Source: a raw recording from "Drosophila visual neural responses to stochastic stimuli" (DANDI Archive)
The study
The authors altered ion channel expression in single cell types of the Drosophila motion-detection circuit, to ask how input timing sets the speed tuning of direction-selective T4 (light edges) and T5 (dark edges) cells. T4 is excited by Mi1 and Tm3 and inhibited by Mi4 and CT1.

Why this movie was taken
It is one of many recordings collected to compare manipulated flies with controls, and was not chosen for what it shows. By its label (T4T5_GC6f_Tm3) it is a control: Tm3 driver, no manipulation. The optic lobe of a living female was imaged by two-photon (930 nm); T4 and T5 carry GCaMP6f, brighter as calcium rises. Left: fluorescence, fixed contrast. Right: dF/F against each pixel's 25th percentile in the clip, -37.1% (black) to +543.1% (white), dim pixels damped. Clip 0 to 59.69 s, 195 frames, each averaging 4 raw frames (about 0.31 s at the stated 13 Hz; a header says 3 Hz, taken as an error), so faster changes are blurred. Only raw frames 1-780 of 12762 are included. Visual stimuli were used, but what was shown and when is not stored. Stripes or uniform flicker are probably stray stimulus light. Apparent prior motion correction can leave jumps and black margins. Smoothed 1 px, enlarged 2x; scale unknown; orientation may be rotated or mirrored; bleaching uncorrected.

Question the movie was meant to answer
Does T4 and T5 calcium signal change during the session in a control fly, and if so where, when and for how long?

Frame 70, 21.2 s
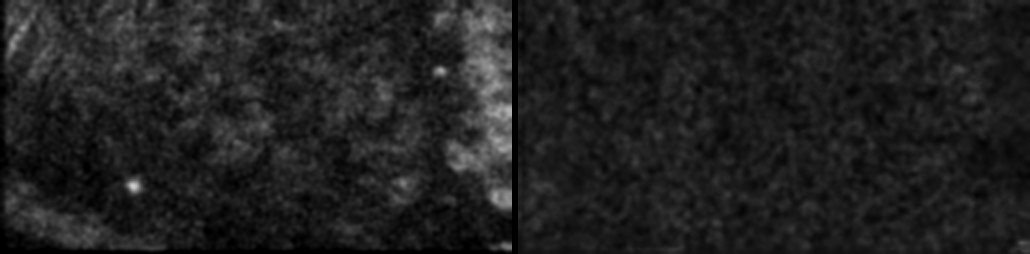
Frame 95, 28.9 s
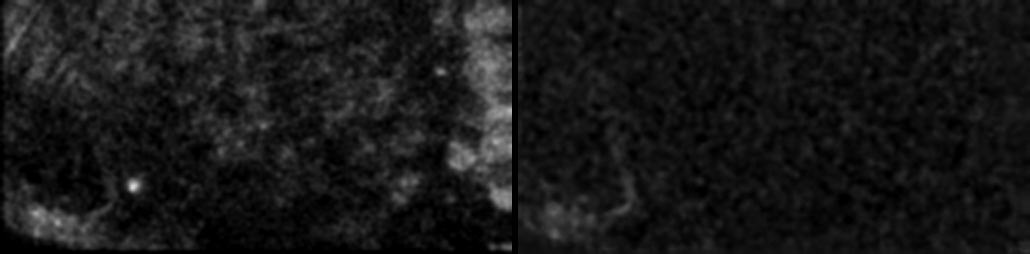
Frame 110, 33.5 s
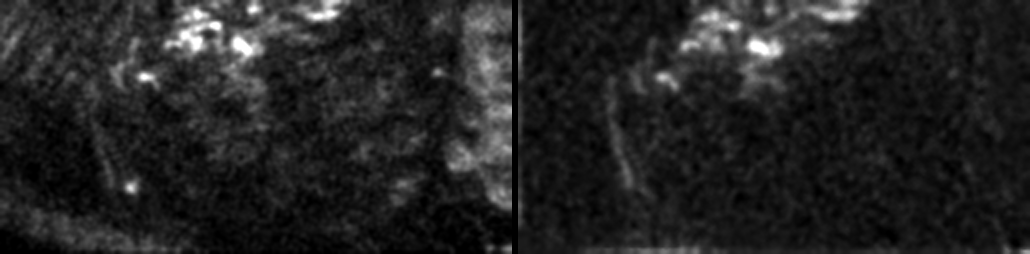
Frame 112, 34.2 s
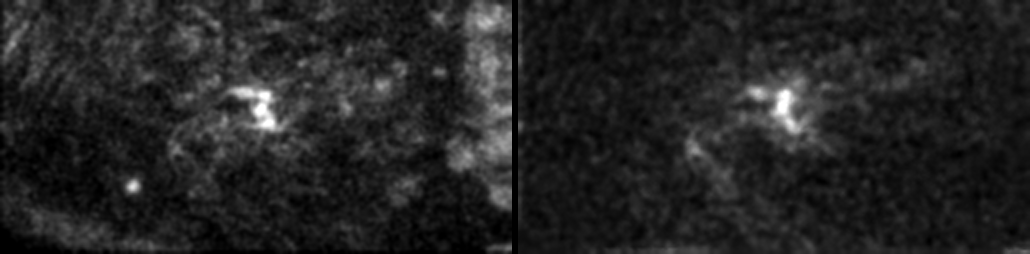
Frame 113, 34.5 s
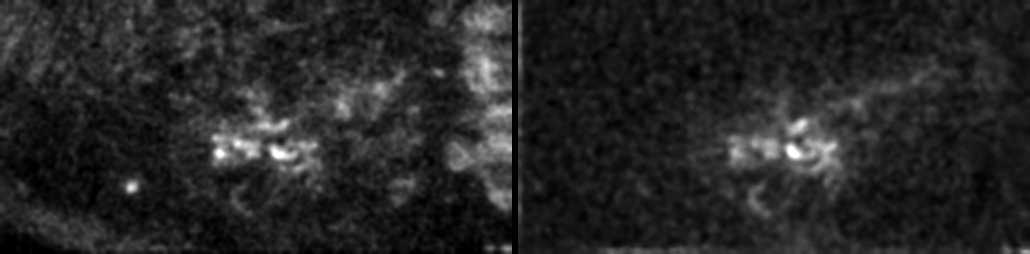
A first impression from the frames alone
A slow succession of fibres lights up over about 6 s, in the opposite order to the terminal front of the same epoch. During the second response the terminals advance from band side to fibre side in about 1.5 s. In the dim zone, activity starts in a short neurite beside the parallel fibres (22.2 s), spreads into branches (25.5 s, 27.1 s), and ends as a hook joining the raised corner band (28.9 s). The active site therefore shifts from fibre side to band side over several seconds. Known anatomy allows the plane to cut T4/T5 axons, dendrites or another neuropil here. A mirrored map, another part of the visual field, or cells driven by slow darkening are all possible. The notes call this a slower course but do not treat it as an ordered sweep.

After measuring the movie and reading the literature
Fly vision fibres light in turn, seconds late
In one control fly, three fine nerve fibres and the tissue band beside them lit up in turn over about seven seconds, mostly after the nerve endings in view had finished; the fibre series was seen once, and a slow visual edge reaching other cells is the likeliest but untested cause.

T4 and T5 are columnar cells whose fibres cross the second optic chiasm between dendrites in the medulla or lobula and terminals in the lobula plate (PMC6797552). The plane probably shows terminals in the middle, a dim fibre zone and a dendritic band in the corner; this is inferred from shape.

What could not be tested comes first: no stimulus log, raw frames or z-stack, and the succession did not recur at the second dark phase of the clip. It is one event of three neurites in one fly, and was found in none of five other movies.

The event itself is real. Neurite A is active at frames 72-80, B at 83-93 and a hook at 92-95, with about a pixel or less of drift and a flat control patch. The terminals in view fire at 76-81; at 83-96, 0 of 270 terminal blocks pass the same threshold that 20 pass at 76-81, although weak residual activity remains.

The description needs correction. A and B are separate parallel neurites, and B and the hook each light together with their own part of the band, so nothing travels from fibre to band. The ordered shift is along the band, left to right, from frame 83 to about 92 (r=0.77, p about 0.02). Its axis differs from the terminals', so 'opposite' is not a strict comparison. Another fibre in the zone fires with the terminals.

In a second fly, rec_15982554, the band shows the same image direction in the same dark phase, more briefly (r=0.93), but no order in the next dark phase. My first reading of that band as simultaneous was wrong. Slow light and dark phases are shared with the main movie in at least four of five others (r=0.84-0.98), and in the light phases fibres and terminals move together and reverse together. Similar work opens recordings with moving edges (PMC13211874). Successive columns answering a slow stimulus, with terminals out of plane, is therefore the best account, about 65 percent.

Several measurements go against it. Only 12 percent of the stray-light fall remains at frame 86 and 4 percent at 93. The band sweep goes right although fibres moved left when terminals moved up. The main band's light response has no order, and the second fly's band runs right to left in both light phases. A delayed response to darkening is the main rival, about 18 percent; late timing is seen in 2 of 4 dark phases in the two responding flies. Averaging four frames cannot create gaps of seconds, but the short excerpt and single plane may hide repeats and terminals. The source paper could not be opened.

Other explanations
1. Delayed or slow dendritic response to darkening itself (rebound, adaptation, slow inhibition), about 18%. For: stray light nearly gone by the hook; in rec_15982554 dark phase 2 the band starts at 162-163 all at once, after most terminals (median peak 153, 90th percentile 159). Against: stepwise order in the main movie; no band response at its second darkening; in rec_15982554 dark phase 1 band onset (82) overlaps the terminals (median 81, 90th percentile 86), so it is not clearly late there.
2. Spontaneous or chance activity of a few cells, about 12%. For: the fibre succession is a single event of 3 neurites. Against: band onset at 82-83 in 2 of 2 flies whose band responded.
3. Depth change revealing static fibres, about 3%. Against: no lateral drift, two neurites 6 px apart, stable landmarks. Pure depth change not excluded.
4. Wave along one neurite into the band, under 2%. Against: B and band left start together.
5. Light leak, registration or splice, under 1%: cannot draw separate fibres; control patch flat.

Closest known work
Nearest, opened: PMC6797552 (passages), EM of the second optic chiasm: T4 and T5 fibres link medulla and lobula to lobula plate with ordered topography and an anteroposterior inversion between medulla and lobula. Same: the expected anatomy of the dim zone. Differs: no activity. Left as new: one calcium example of fibre-plus-band units lighting in turn when in-plane terminals are quiet.
PMC13211874 (opened, passages): T4/T5 GCaMP6f recordings began with ON and OFF edges in four directions at 20 deg/s. Same: a plausible stimulus. Differs: another study, axon terminals only.
PMC5047565 (opened, passages): topographic, direction-specific terminal responses to gratings. Differs: no fibres or dendrites.
PMC8371135 (opened, passages): contrast-opponent T5 inputs, direction selectivity in T4/T5 dendrites. Differs: no delayed band response in the passages read.
PMC5582866 (abstract only): T4 ON, T5 OFF, four subtypes each.

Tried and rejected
Lateral drift, one branching neurite and fibre-to-band travel: rejected. My earlier reading that the band of rec_15982554 responds simultaneously in dark phase 1 was wrong: finer position-by-position onsets show left-to-right order. The bootstrap half-onset of band left (71) was not used, since the smaller early rise and the frame edge distort it. 'Max band' numbers in a check are raw units, not evidence. Repeat at the second dark phase: not found, though the same band measure detects the light response at 30-35.
Processing: each frame averages 4 raw frames (0.31 s) with smoothing, so order finer than that is unreadable, but averaging cannot create gaps of 2-3 s between A, B and hook. The clip is 780 of 12762 raw frames, so one-off status may be due to excerpting. A single plane can hide the terminals and missing fibre parts. If the header's 3 Hz were right, durations grow 4.3-fold, order unchanged.

